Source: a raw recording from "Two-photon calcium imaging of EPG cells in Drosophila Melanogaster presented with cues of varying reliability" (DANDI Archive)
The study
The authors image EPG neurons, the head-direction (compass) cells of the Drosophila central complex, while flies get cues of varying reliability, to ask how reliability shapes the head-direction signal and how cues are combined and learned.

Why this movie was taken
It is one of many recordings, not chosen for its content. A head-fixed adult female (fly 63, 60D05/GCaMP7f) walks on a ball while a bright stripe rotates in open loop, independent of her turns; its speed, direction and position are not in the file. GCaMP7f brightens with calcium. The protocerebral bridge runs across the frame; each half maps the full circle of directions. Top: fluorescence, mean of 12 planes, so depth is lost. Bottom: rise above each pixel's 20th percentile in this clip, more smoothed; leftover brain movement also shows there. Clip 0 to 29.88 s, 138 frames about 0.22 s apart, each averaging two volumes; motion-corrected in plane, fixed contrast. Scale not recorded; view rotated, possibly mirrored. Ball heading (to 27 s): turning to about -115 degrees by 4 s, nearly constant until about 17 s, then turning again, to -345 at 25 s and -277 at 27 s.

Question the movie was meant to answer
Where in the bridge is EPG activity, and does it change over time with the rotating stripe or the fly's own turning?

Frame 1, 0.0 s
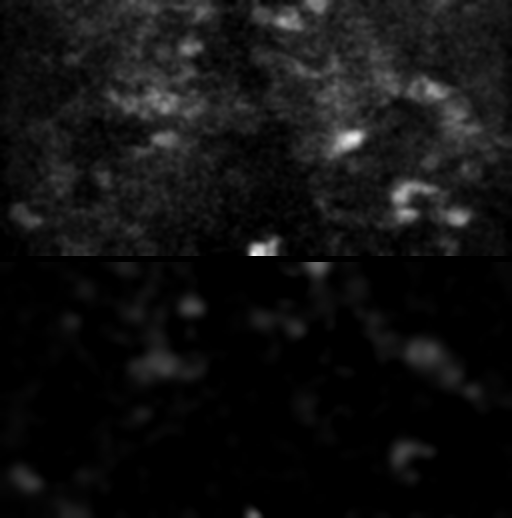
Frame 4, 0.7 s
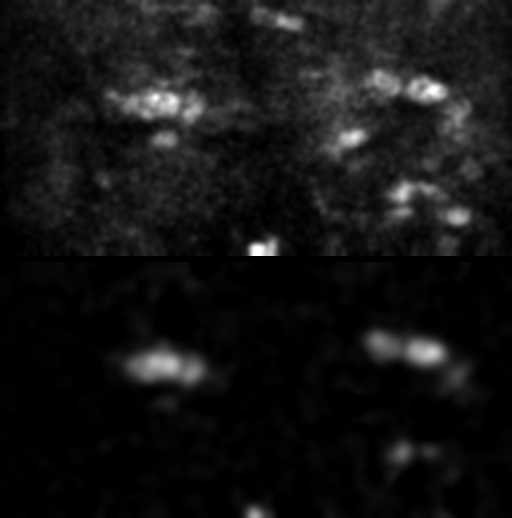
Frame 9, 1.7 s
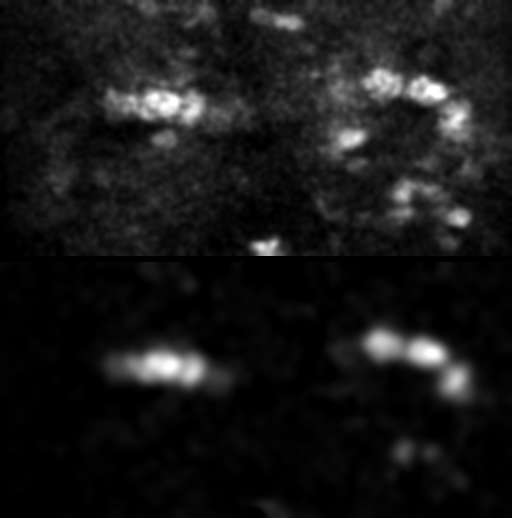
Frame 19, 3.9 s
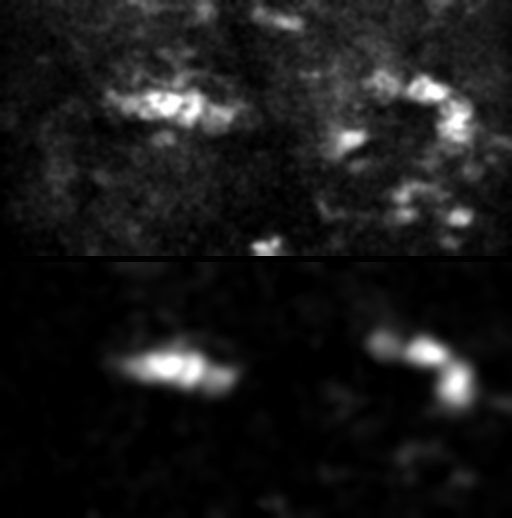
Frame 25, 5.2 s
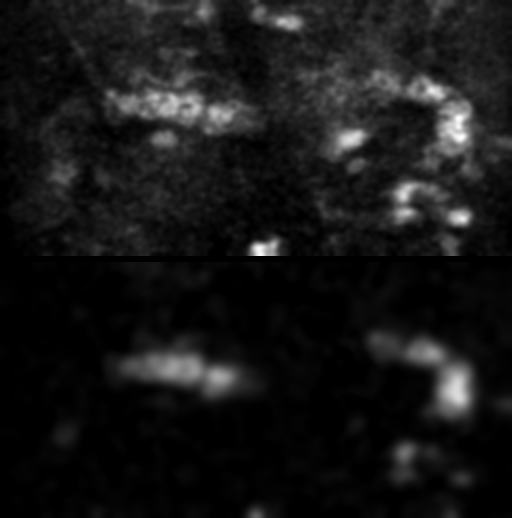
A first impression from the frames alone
The bump's itinerary nearly repeats after about 16-17 s, although the fly behaves differently in the two passes. Seen: the clip opens with weak activity, and the bump builds in the outer arching half and its partner patch. It edges forward (2.4-5.2 s), the arching glomerulus nearest the midline recovers slightly (to 6.8 s), and the bump collapses (8.5 s). It reappears at the arching half's inner end and the opposite far outer end (8.9-10.7 s), then edges forward with the bend glomerulus emerging (about 13.4 s). The second pass follows a similar order: weak at 15.7 s, rebuilt in the same outer glomeruli, forward at 20-21 s, midline-side recovery from 22 s, dispersal at 25.3 s, the same inner/far-outer pair by 25.7 s, and the same forward step with the bend glomerulus by 29.7 s. Most counterparts lie about 16-17 s apart. Yet she was still during 4-17 s and turning for most of 17-27 s. Inference: a hidden periodic input, most simply the open-loop stripe, sets the itinerary, while turning mostly changes gain and detail. The half-ring move at 25.3 s, noted as backward, may then be the second occurrence of the 8.5 s crossing, since half a ring is nearly ambiguous in direction. The clip holds fewer than two cycles, so chance similarity is possible.

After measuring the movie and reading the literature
Fly compass probably follows an unseen rotating stripe
In one recording, a fly's compass activity returned to nearly the same positions about 17 seconds later, although the fly stood still for most of the first pass and turned for most of the second, probably because it followed a stripe circling the fly, but the path of the second pass was not an exact repeat.

The stripe's position is not in the file, so the test that would settle the cause cannot be run. What is seen: in one movie the compass bump returns to nearly the same places about 17 s later (r 0.85 at 16.8 s, 0.02 at 8.7 s), in both half-bridges, and a 17.1 s sinusoid explains 70% of the variance. This is one recurrence. Surrogate bumps with the same drift do as well in 8% of runs, so the movie alone does not prove periodicity.

The case for the stripe comes from other recordings. All 4 of the 4 other open-loop movies opened, from four flies, recur regularly at 62, 94, 60 and 185 degrees per second, close to listed stripe speeds, and in the 3 tested ball heading adds almost nothing. In the main movie the bump moved about 300 degrees while the ball was still, so turning is not needed to move it. A stripe-driven bump is the likely and ordinary explanation. Nearest opened work shows the bump tracking bars jumped in open loop, and the source's Methods assign this stimulus to Extended Data Fig. 7.

Several measurements go against the simplest version. The period implies 21 degrees per second; the slowest listed stripe is 30. A 30 degree stripe plus self-motion is a serious rival: it fits the turning epoch slightly best, though the still-period slope excludes full tracking. During turning, the fitted bump velocity reverses and heading gain is 0.40-0.75. So the claim that turning changes only gain and detail is not supported here.

The claim of a repeated order also fails in part. After about 22 s the bump retreats, and the second half is almost a standing wave. The 8.5 s crossing is just one patch fading as another rises, so it has no readable direction; the 25.3 s crossing is not such a blend, since the arch glomeruli light strongly. They join the same states but differ in course.

In the same fly's second movie all three turning crossings light the arch likewise (4 of 4 in total), while only one still crossing, in the main movie, is bright enough to judge well. The turning crossings are brighter, stripe speed may differ, and the wave index there is not lower when turning. Averaging of planes and volumes and calcium decay could blur a fast passage, but not make the 17 s return. The difference is a lead in one fly, not a finding.

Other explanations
1. A 30 deg/s stripe with self-motion contributing (about 20%). For: listed speed; velocity 30 with heading gain 0.8 gives 0.76 against 0.81 at best; during turning, 31 with gain 0.75 fits slightly best (0.69). Against: still-period slope interval 14.6-28.1; R2 0.06 at 11.5 s; no such gain in the three other movies.
2. Persistent spontaneous drift with chance return (about 10%). For: 8% of surrogates; closed-loop movie r 0.54 near 15 s. Against: periodicity in 4 of 4 other open-loop movies.
3. Switching between two patches instead of rotation (about 10% as a full account). For: blocky matrix; antidiagonal match 0.70 nearly equals lag match 0.74; travelling index 0.09 in the second half; the 8.5 s crossing is a blend. Against: ordered advance within blocks, index 0.46 in the first 17 s.
4. Movement, bleaching or duplicated frames (<2%): paired glomeruli move together, brightness returns, no duplicated frames.
5. Averaging: 12-plane mean, 2-volume averaging (0.22 s), smoothing and calcium decay can turn a fast passage into simultaneous activity, and can create an apparent jump at 8.5 s. They cannot create a 17 s return. They do not light the arch above both neighbouring states at 25.3 s, but a slow wide bump or two simultaneous routes remain possible. The 30 s excerpt limits the count to one recurrence.

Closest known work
Nearest opened: PMC10881393 (passages): in open-loop bar jumps the EPG bump tracks the bar angle. Same: the cue moves the bump without the fly's turn. Differs: 2-s jumps, not rotation.
PMC12321575 (passages): same data set and stimulus in Methods; recurrence not found in text.
PMC5306390 (passages): model; bump follows a moving bar and may slide or jump. Differs: simulation.
PMC5440168 (passages): self-motion integration; searched words found no open-loop rotation.
PMC12724720 (passages): visual plasticity; no open-loop match.
PMC4704792 (recalled id, not in the open collection): not read.
Left as new: nothing in kind for cue following; only the contrast between crossings in one fly was not found, after a limited search.

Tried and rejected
Duplicated frames: none. 11.5 s period: poor. Heading alone: 0.31. My earlier count of three informative still crossings was too generous and my reading of 8.5 s as a forward path was not supported: it is a blend. Travelling-wave index does not separate still from turning cleanly: other fly-63 movie 0.20 still, 0.29-0.32 turning, the opposite of a simple 'retreats when walking' account; fly 64 0.67 in its mostly still window and 0.37-0.44 turning; fly 68 -0.11 and -0.20; fly 65 -0.32 and 0.08. Unwrapped phase is unreliable when the bump splits or in fast movies. Fly 65 was left out of the phase regression because its pairing was weak (0.55). First blend run failed partway and was repeated.

